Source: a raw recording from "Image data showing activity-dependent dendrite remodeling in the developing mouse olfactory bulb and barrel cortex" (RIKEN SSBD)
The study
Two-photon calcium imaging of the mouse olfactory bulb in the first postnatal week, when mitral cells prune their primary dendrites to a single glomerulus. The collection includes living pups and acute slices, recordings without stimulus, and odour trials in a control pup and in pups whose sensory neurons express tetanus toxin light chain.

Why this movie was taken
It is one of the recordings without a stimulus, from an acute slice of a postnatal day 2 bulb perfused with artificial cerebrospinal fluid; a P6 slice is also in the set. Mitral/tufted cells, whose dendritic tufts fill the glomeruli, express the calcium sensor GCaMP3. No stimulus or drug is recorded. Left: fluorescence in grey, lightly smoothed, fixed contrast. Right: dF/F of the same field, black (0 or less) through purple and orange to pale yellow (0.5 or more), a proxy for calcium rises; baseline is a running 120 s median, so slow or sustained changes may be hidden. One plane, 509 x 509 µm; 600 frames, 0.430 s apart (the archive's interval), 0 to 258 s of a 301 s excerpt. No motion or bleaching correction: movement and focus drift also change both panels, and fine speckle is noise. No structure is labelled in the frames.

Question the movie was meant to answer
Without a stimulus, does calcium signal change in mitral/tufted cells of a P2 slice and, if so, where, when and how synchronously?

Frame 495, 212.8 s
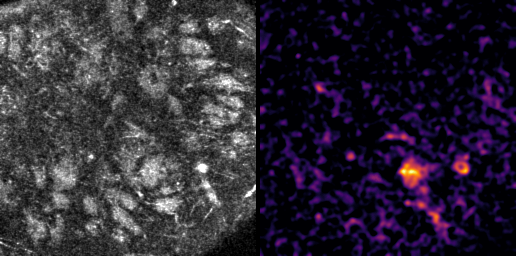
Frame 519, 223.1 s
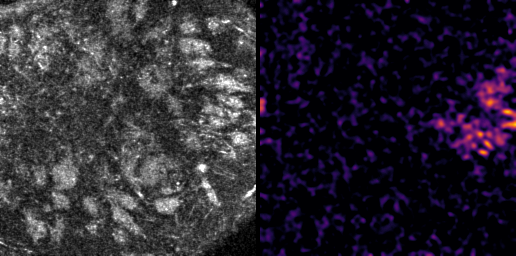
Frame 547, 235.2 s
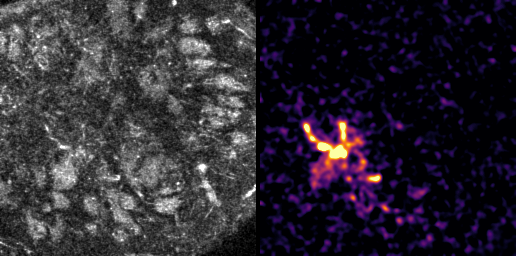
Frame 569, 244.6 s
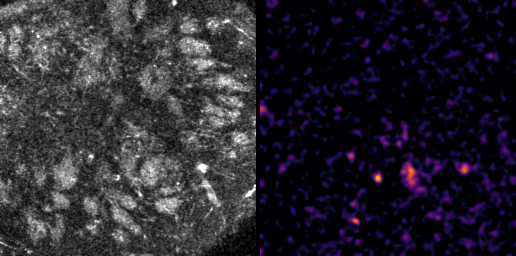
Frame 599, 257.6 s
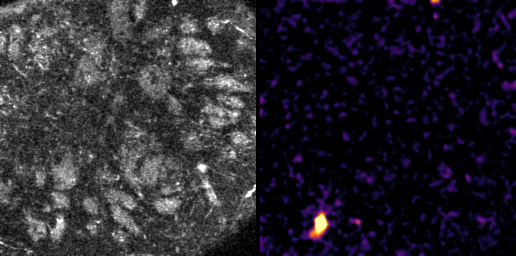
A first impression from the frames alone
A rare event reveals a branched cell that saturates before the tuft it adjoins. Two processes that converge above the lower-left tuft saturate at 234.7 s with little tuft signal; the tuft rises from 235.2 s. No other comparable activation appears in the notes. If it is one cell, calcium has outlined several dendrites of a mitral/tufted cell at an age when pruning is unfinished, and that cell may have helped start a tuft event. Crossing dendrites of different cells, or input from another plane, would look similar.

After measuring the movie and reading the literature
One forked process fires before nearby tuft
In a slice of newborn mouse olfactory bulb, a forked set of nerve-cell processes lit up once in about four minutes, roughly half a second before the tissue around it and the neighbouring dendritic tuft; whether it is one cell, and whether it set the others off, was not tested.

What is missing comes first. No fill, z-stack or stimulation exists, so neither one cell nor cause can be tested, and the sequence was seen once: 1 of 27 events of the lower-left tuft, in one P2 slice.

At 234.4-234.7 s (frame 546) two thin processes above the tuft and a punctate cluster joining them jump from baseline to about 1.2-1.4 dF/F within one frame. The whole tuft is then 0.04 and rises to 0.25 and 0.61 over the next two, half-rising 1.5-1.6 frames later. The order is in the grey data, where few branch pixels clip. The tuft third facing the junction is already slightly up at 546 (0.17), so precedence applies to most of the tuft, not to its near edge.

Processing is an unlikely source. The dF/F panel is blurred by 4 um, but timing was measured on lightly smoothed single grey frames. No frame is duplicated or blended, nothing shifts, and the field elsewhere is unchanged. Blur can explain the ring nearest the branches. One plane means an out-of-plane start would be invisible, and the excerpt limits how often the cell could be seen to fire.

Three comparisons make the event unusual. The branches do not rise above their flanks in the other 26 tuft events. The 12-30 um surround reaches 0.51, against 0.29 in the next event, though the 30-60 um ring is only just the largest. The near third of the tuft exceeds the far third by 1.51, where the other 26 reach at most 1.10; this is weaker than a first measurement that included pixels beside the junction.

Other measurements go against ignition by the cell. Within 60 um the surround does not switch on in order of distance. A hook-shaped process about 70 um away starts in the same frame, and is active at other times too. The early timing is the shortest interval only if a double peak is merged, otherwise second shortest. A second branched process bursts five times without recruiting the patch beside it (0 of 5), so the first reader's uniqueness holds for this cell only. Chance alone gives a tuft peak within two frames 9% of the time. In P6, 1 of 6 measured process events, at the field edge, has a surround lag; 4 do not and 1 is unusable.

The nearest paper opened, the group's review PMC11873734, reports P1-2 waves carried by dendrodendritic glutamate. Local co-activation is therefore expected. What remains new is one resolved example of a forked process leading most of a tuft; the primary paper was not available to read. I put precedence at 0.95, one cell at 0.65 and causal contribution at 0.3. A shared drive reaching this cell first is at least as likely. Single-cell stimulation with fast volumetric imaging would decide.

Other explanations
(1) Shared hidden drive reaching this cell first, from another plane or a passing wave (about 0.45). For: no orderly outward spread, the near tuft edge and a hook-shaped process about 70 um away also begin at 546, P1-2 waves are known. Against: no in-plane pixel cluster above z 5 in 540-545; this cell is not recruited in the other 26 events. (2) Two or more cells crossing or coupled (about 0.3): no soma, punctate junction; against: joined component, same onset and amplitude, jointly silent otherwise. Compatible with (1). (3) Chance coincidence with a regular tuft event (about 0.1): 9% by chance; against: lopsided tuft and largest surround. (4) Damaged cell releasing transmitter (about 0.1): would fit a one-off; return to baseline by about 551-552 gives no support. (5) Motion, focus, clipping, blended or repeated frames (below 0.03): excluded, checks. (6) Tuft lag from lower dF/F in a bright tuft (about 0.05): half-rise scaled to each region's own peak still lags.

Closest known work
Nearest opened: PMC11873734 (Imai review): same system, age and spontaneous waves by glutamate spillover; what is left as new is one example of a resolved forked process active before most of a tuft. PMC10644373 (opened, passages): multiple primary dendrites early, mostly single by P4-P6; anatomy only. PMC7756102 (opened, passages): about half of mitral cells already have a single tufted apical dendrite before birth; asks for calcium imaging of developing branches. PMC8664379 (opened, passages): little tufted-to-tufted excitation within a glomerulus, which counts against one-cell ignition, though in another preparation. PMC3704672 (not opened, abstract in search): leader neurons before network bursts in culture. PMC5209361 (not opened, abstract): wave initiation zone in embryonic brainstem.

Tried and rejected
Duplicate or blended frames: none. Global shift: none. In-plane precursor at 540-545: none above z 5. 'Nearest tissue first': withdrawn within 60 um. Strong lopsidedness 0.82/0.29: reduced to 0.70/0.46 once pixels near the junction were removed. 'Shortest interval': holds only with 352/355 merged. Hook as a unique partner of this event: rejected, it is also active at 502-503 and repeatedly from 556 on. Branched processes generally recruit neighbours: not supported, 0 of 5 at lower right; that patch does fire at 588-590, so it can respond, and surround there rose in the same frame at 105 and 203, not later. Wave speed: not claimed, later events overlap. The 'first>4sd = 541' entries in a check are not usable. Unpruned primary dendrites: not testable; they run away from the tuft and may be lateral. First shape scan missed the event, the looser one found it.

